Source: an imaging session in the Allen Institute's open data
# Slow starters and a dissenter: seven somatostatin cells in the visual cortex of a mouse

When a repeating picture is swapped for another, visual cortex is expected to respond most to the first appearance of the newcomer. Two of the seven inhibitory neurons described here responded most to its second appearance, three quarters of a second later, and a third reached full strength only then. A fourth did the opposite. It peaked on the first appearance, and it was excited just as much when the picture stayed the same and the eye moved. This cell also broke ranks when the mouse became alert: the other six multiplied their visual responses by two to eight, while it grew quieter and more selective.

All seven belong to one genetic class and lay within 0.4 mm of each other. The mouse did its task poorly that day and eventually gave up, so their differences can also be seen in long stretches free of licking, reward and running.

## The circuit and the experiment

Somatostatin (Sst) cells are one of the main classes of cortical inhibitory neuron. Other work has shown that most are Martinotti cells, which collect excitation from nearby pyramidal neurons and return inhibition to pyramidal dendrites. Each excitatory input is weak but strengthens during a burst, so Sst cells respond best to sustained, coordinated activity. They inhibit, and are inhibited by, another class of interneuron, the VIP cells.

This Allen Institute recording comes from the primary visual cortex of one adult male mouse, 275 micrometres deep, about the bottom of layer 2/3. Its Sst cells made the calcium indicator GCaMP6f, which brightens when a cell fires. Of thirteen outlined sources, seven were clear cell bodies, called A to G here. The other six were irregular patches, probably Sst processes or cells out of focus, and are not counted as cells.

For an hour, natural pictures flashed for a quarter of a second, separated by half a second of grey. One picture repeated, typically ten to fifteen times, and then changed to another of a set of eight. Licking within three quarters of a second of a change earned water. Occasionally a flash was left out. Five minutes of grey screen came before and after, and the session closed with ten passes of a 30-second film.

The mouse knew these pictures from 42 earlier sessions. Yet it licked in time for only 17 of 296 changes (6%), no more often than for sham changes in which the picture stayed the same (2 of 42). At first it was slow and erratic rather than oblivious. In the first 36 minutes it licked nearly 1,400 times, often prematurely. It also answered 44 of the 144 changes it missed in that time (31%) one flash too late, typically 1.2 seconds after the change, whereas only 6% of ordinary repeats drew such a lick. It earned nothing after minute 36 and all but stopped licking after minute 44. It seldom ran, while its pupil, an index of arousal, swelled and shrank.

## The cells need something to see

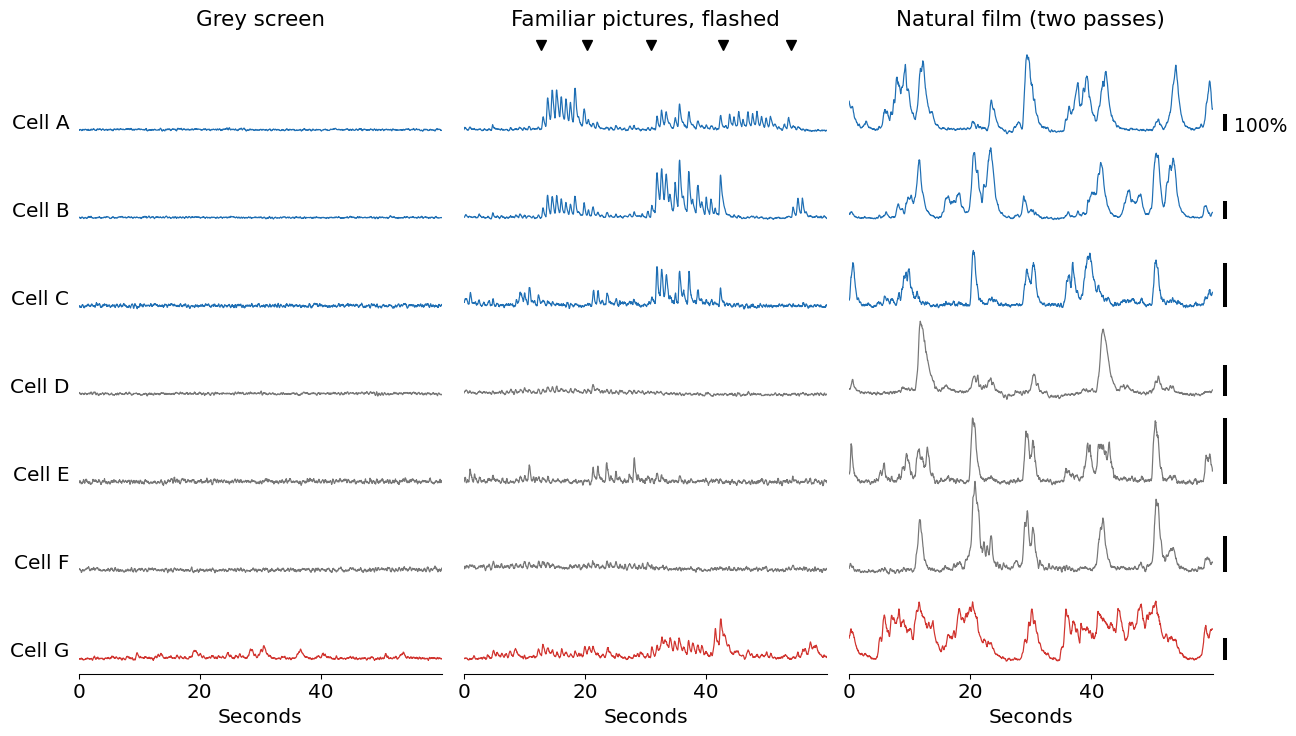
*One minute of each kind of screen. Triangles mark picture changes. Each bar at right is a doubling of that cell's resting fluorescence. Blue cells respond more to the second flash of a new picture than to the first; the red cell is the exception to most rules.*

On a grey screen, six of the seven cells were nearly silent. In about nine minutes they produced two detectable calcium events between them, whereas cell G produced 33. Isolated spikes probably escape detection, so this means an absence of strong firing.

Flashed pictures drove all seven. Responses reached half height 90 to 130 milliseconds after the picture appeared and peaked around the time it vanished. No cell gave a separate response to its disappearance, and none rose during the 177 omitted flashes. When the hour of flashes ended, the cells fell quiet within a few seconds. VIP cells in the same task are known to do the reverse, being suppressed by familiar pictures and ramping up through omissions (Garrett and colleagues, 2020).

The film showed how much the cells had held in reserve. Their mean fluorescence was 2 to 23% above rest during the flashes and 17 to 128% above rest during the film, a rise of 4.6 to 10 times in individual cells. Cells D and F looked feeble in the task, peaking at 19% and 17% for their best pictures, but reached 192% and 130% at their best moments of the film. Every cell repeated its own pattern from pass to pass, with correlations of 0.64 to 0.87, against at most 0.15 expected by chance.

The film did rouse the mouse, but its advantage was still 3 to 11 times with the animal stationary and pupil size matched. Much of that is simple accumulation, because the film is on three times as much as the flashes and calcium builds up. In five cells the matched advantage was only about three to four times, and only E and G clearly exceeded it. Their excess may reflect a preference for continuous, changing input that keeps pyramidal cells firing, though familiarity and motion cannot be separated here. A weak response in the task was, at any rate, no sign of a weak cell.

## A new picture recruits the cells at different times

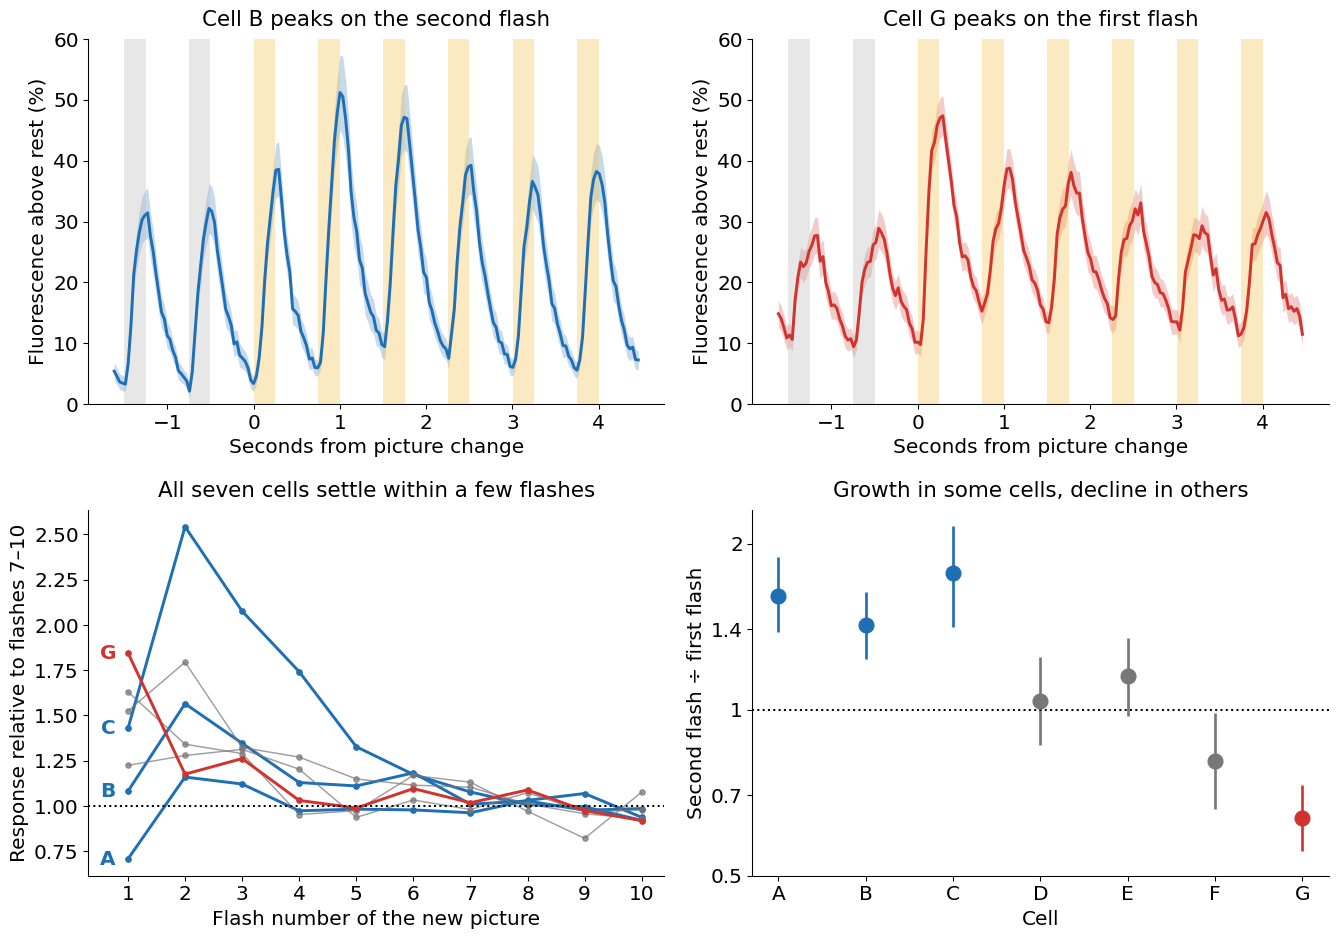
*Responses around 166 changes during which the mouse neither licked nor ran. Grey bands are the old picture, yellow bands the new. Shading shows standard errors and bars show 95% intervals. A response is the rise caused by one flash, allowing for what remains of the last.*

**Three cells start slowly, and two of them peak late.** Cells A, B and C responded 1.6, 1.4 and 1.8 times as strongly to the second flash of a new picture as to the first. In B and C the second flash was a true peak, about 1.5 times and more than twice the response they would give after many repeats. Cell A had no clear peak. It gave only 0.7 of its settled response to the first flash and was near that settled level from the second onward. Cells D and E responded about equally to the first two flashes, and F and G declined. By the fifth or sixth flash, three to four seconds after the change, all were close to a settled level.

The surrounding mesh of labelled processes, which pools many Sst cells, showed the sum of these patterns. On 212 changes that drew no lick, even a late one, its first four responses were 1.6, 1.6, 1.4 and 1.15 times the settled level. A change therefore left the local Sst network more responsive from the first flash and for two to three seconds, even when the animal did not act on it.

A delayed jolt of arousal could mimic a late peak, for the pupil widened by about 6% after missed changes, and it does explain some of it. After allowing for pupil, running, licking and eye movement across the whole hour, the growth from first to second flash was 1.6 in cell A, 1.3 in B and 1.4 in C. It persisted in all three through the last 16 minutes of the task, when the mouse hardly moved.

The indicator is a harder rival, since calcium left from one flash can make the next look larger. Changes away from a cell's favourite picture test this in A and B, where they leave about twice as much fluorescence before the first flash as before the second. Cell B still grew 1.4-fold on these changes. Cell A showed no clear growth, so its slow start may owe something to the indicator or to lingering excitation. In cell C too little fluorescence remained for the test to work.

One possible mechanism is a contest between two processes. Pyramidal synapses onto Martinotti cells strengthen with use, while the pyramidal cells themselves adapt to a repeated picture. A change calls up a fresh set of pyramidal cells whose synapses are not yet primed. Strengthening would win on the second flash and adaptation thereafter. This is a guess, since it needs the priming to outlast half a second of grey, and a brief burst of VIP inhibition at the change could give the same result. Mixed dynamics are known in this class: during ten seconds of high-contrast stimulation, Heintz and colleagues (2022) found 68% of Sst cells depressing and 32% sensitizing.

**One cell is refreshed by a change, a pause or an eye movement.** Cell G gave 1.85 times its settled response to the first flash of a new picture, and had lost most of that excess by the second. It favoured the first flash for all eight pictures. That looks like a change detector, but two other events had similar effects.

The first was a pause. After an omitted flash, the same picture evoked 1.45 times the response it had evoked before the gap. The other six cells did not recover in this way (0.8 to 1.05 times).

The second was an eye movement. On 61 occasions the eye jumped sideways during the grey interval between two flashes of the same picture. Cell G gave 0.9 of its usual response just before the jump, 2.3 times its usual response just after, and had fallen back to 1.3 on the following flash. Eye movements come with arousal, but the boost survived allowance for pupil and body movement, at 2.5 times (95% interval 1.9 to 3.0). The other cells also gave two to four times their usual response, but they were already raised before the jump. With the same allowance they gained less, 1.2 to 1.8 times.

One mechanism would account for all three effects. Cell G probably draws on inputs that tire after a single flash and are tied to particular places on the retina. A new picture or a shifted eye reaches rested inputs, and a pause lets the tired ones partly recover. No expectation about the task is needed. A signal from the eye-movement system remains possible, however. Nor is an eye movement equivalent to a new picture for every cell: cell A, which a change weakened, was not weakened by a shift of gaze.

## Arousal turns six cells up and one cell down

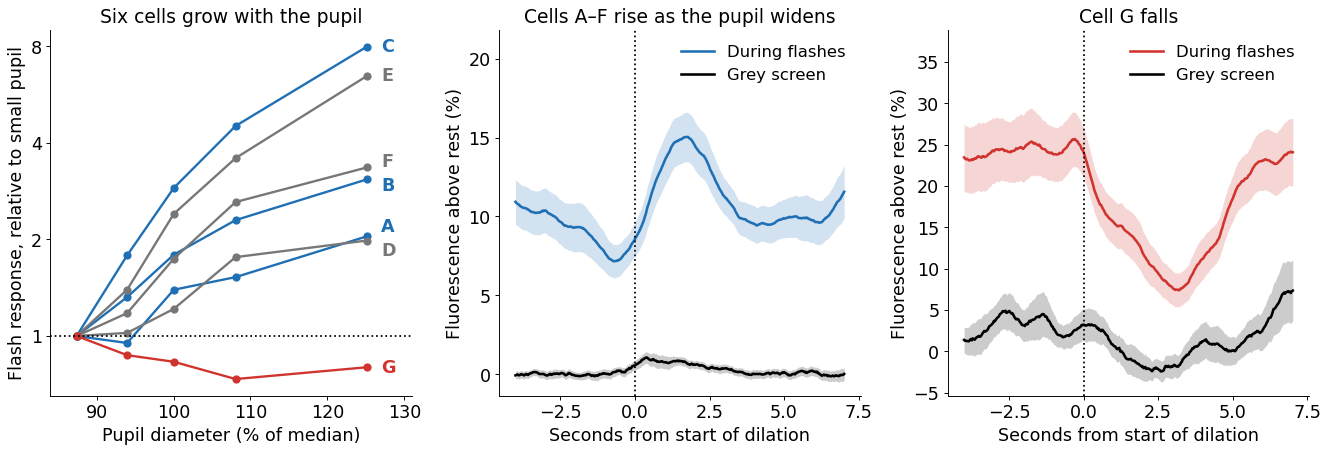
*Left: flash responses at five pupil sizes, allowing for which picture was shown and how often it had repeated. Middle and right: activity around spontaneous dilations, with standard errors.*

**In six cells, arousal multiplies the visual response.** Between the fifth of flashes with the smallest pupil and the fifth with the largest, pupil diameter went from 87% to 125% of its median. Over that range the responses of cells A to F grew 2 to 8 times, typically about threefold. Each increase lay well beyond chance and appeared in both halves of the hour. This is as large as the effect of picture identity, for a cell's favourite picture evoked 1.9 to 4.5 times the response to a middling one.

The six cells waxed and waned together. Their joint fluctuations best matched the pupil about 0.8 seconds later (correlation 0.47), as expected if a common arousal signal reaches cortex before the sluggish iris responds. Their preferences mostly stayed put: five of the six had nearly the same profile across pictures at small and large pupil (correlations 0.94 to 0.98).

Licking or movement of the running disc accompanied two thirds of the flashes with the widest pupil, but neither was required. On 2,282 flashes without running, licking, eye jumps or appreciable brain movement, responses still grew 1.3 to 3.8 times across a narrower range of pupil sizes. Vision, in contrast, was nearly essential for a detectable rise. Spontaneous dilations during the flashes raised the six cells' fluorescence by 5.0 percentage points on average (85 dilations). Dilations of similar size on the grey screen raised it by 0.8 (24 dilations).

A simple version of the standard circuit predicts the opposite: arousal excites VIP cells, which silence Sst cells. Pakan and colleagues (2016) and Dipoppa and colleagues (2018) showed that this fails during vision, when running increases Sst responses. The present cells show the same dependence on vision in a mouse that hardly runs. Stronger pyramidal drive is one likely cause. Acetylcholine is another, since it depolarizes Martinotti cells through nicotinic receptors (Obermayer and colleagues, 2018) and could bring a silent cell closer to threshold. The wider pupil also admitted about twice as much light, and that contribution cannot be ruled out.

**In cell G, arousal removes the background and spares the favourite.** With the pupil small, this cell was the most active of the seven, averaging 33% above rest. With the pupil wide it averaged 12%. On average it dropped as a dilation began, reached a low about three seconds later, and recovered by about six.

The suppression was selective. Its responses to seven of the pictures, taken together, were halved (0.51 times; 95% interval 0.43 to 0.62). Its response to its favourite picture held up, at 1.4 times overall and 1.0 on the few flashes free of licking, running and eye jumps. A cell that responded to most pictures in the quiet mouse responded mainly to one in the alert mouse. Movement out of the focal plane would have dimmed all its responses alike, and light from the surrounding tissue would have pushed them up.

Cell G's picture preferences closely matched those of cells B, C and E (correlations 0.82 to 0.91), the nearest of which lay 140 micrometres away. It therefore seems to receive similar visual information and to differ in how brain state acts on it. Extra inhibition during arousal, perhaps from VIP cells, offset by stronger excitation from the best picture, would produce this sharpening.

It may be a different kind of Sst cell. Bugeon and colleagues (2022) found that putative Martinotti cells in visual cortex are more active during running, whereas a faster-spiking Sst type marked by the gene Tac1 is most active in quiet, synchronized states. Cell G resembles the second type. That is a guess from one cell whose genes and axon are unknown.

## What a handful of inhibitory cells can tell

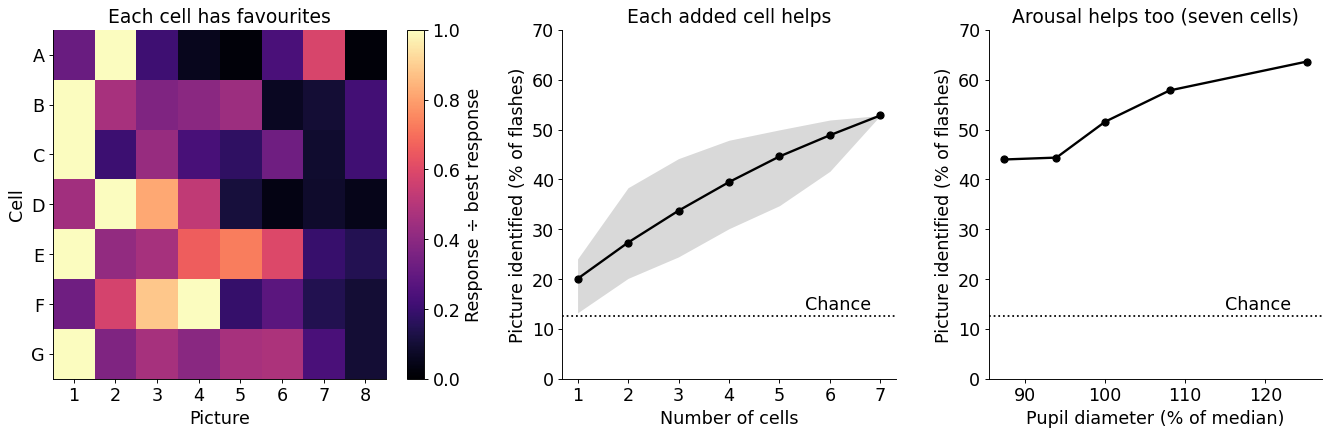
*Left: each cell's relative response to the eight pictures. Middle and right: how often a single flash can be identified from the cells' responses, in stretches of the session not used to learn their preferences. The band spans the worst and best choices of cells.*

The cells were far from interchangeable. Four shared one favourite picture, two shared another and cell F preferred a third. Cell A all but ignored three of the eight. Six cells kept the same favourite in both halves of the hour. Each presumably pools a biased sample of nearby pyramidal cells.

One cell identified the picture on 20% of single flashes on average, where guessing gives 12.5%. Three cells reached 34% and all seven 53%, with no plateau yet. Adding the six patches gave 67%. Pupil, gaze and movement alone gave 13%, so the information was visual. The same seven cells also tracked pupil size, with a correlation of 0.45.

Arousal mattered more to this signal than the task did. Accuracy rose from 44% at the smallest pupil to 64% at the largest, perhaps partly because larger responses stand further above measurement noise. It was 51% before the mouse's last reward and 54% afterwards. On changes the mouse missed, the seven cells distinguished the change from the preceding repeat 67% of the time, against 50% by chance, and cell G alone managed 65%. The mouse's failure was therefore not a failure of the pictures to reach visual cortex, as its late licks also suggest. Its 17 successes are too few to show whether these cells influence detection.

## What it adds up to

In this patch of cortex, Sst activity depended on three things: what was on the screen, how long it had been there, and how alert the animal was. Most of the cells were nearly silent without a stimulus and were amplified by arousal. Three reached full strength only once a new picture had repeated. One was active at rest, quick to tire and mostly suppressed by arousal. An average over the class would hide both the late peak and the dissenting cell.

If their calcium signals reflect the inhibition they deliver, a new scene would be restrained from its first glimpse, but by a changing cast: cells like G first, and cells like B and C on its repetition. Arousal would shift inhibition from cells like G to cells like the other six. Both ideas are conjecture, because no pyramidal cell was recorded. Seven cells in one mouse show that these behaviours can exist side by side, but not how common each is.

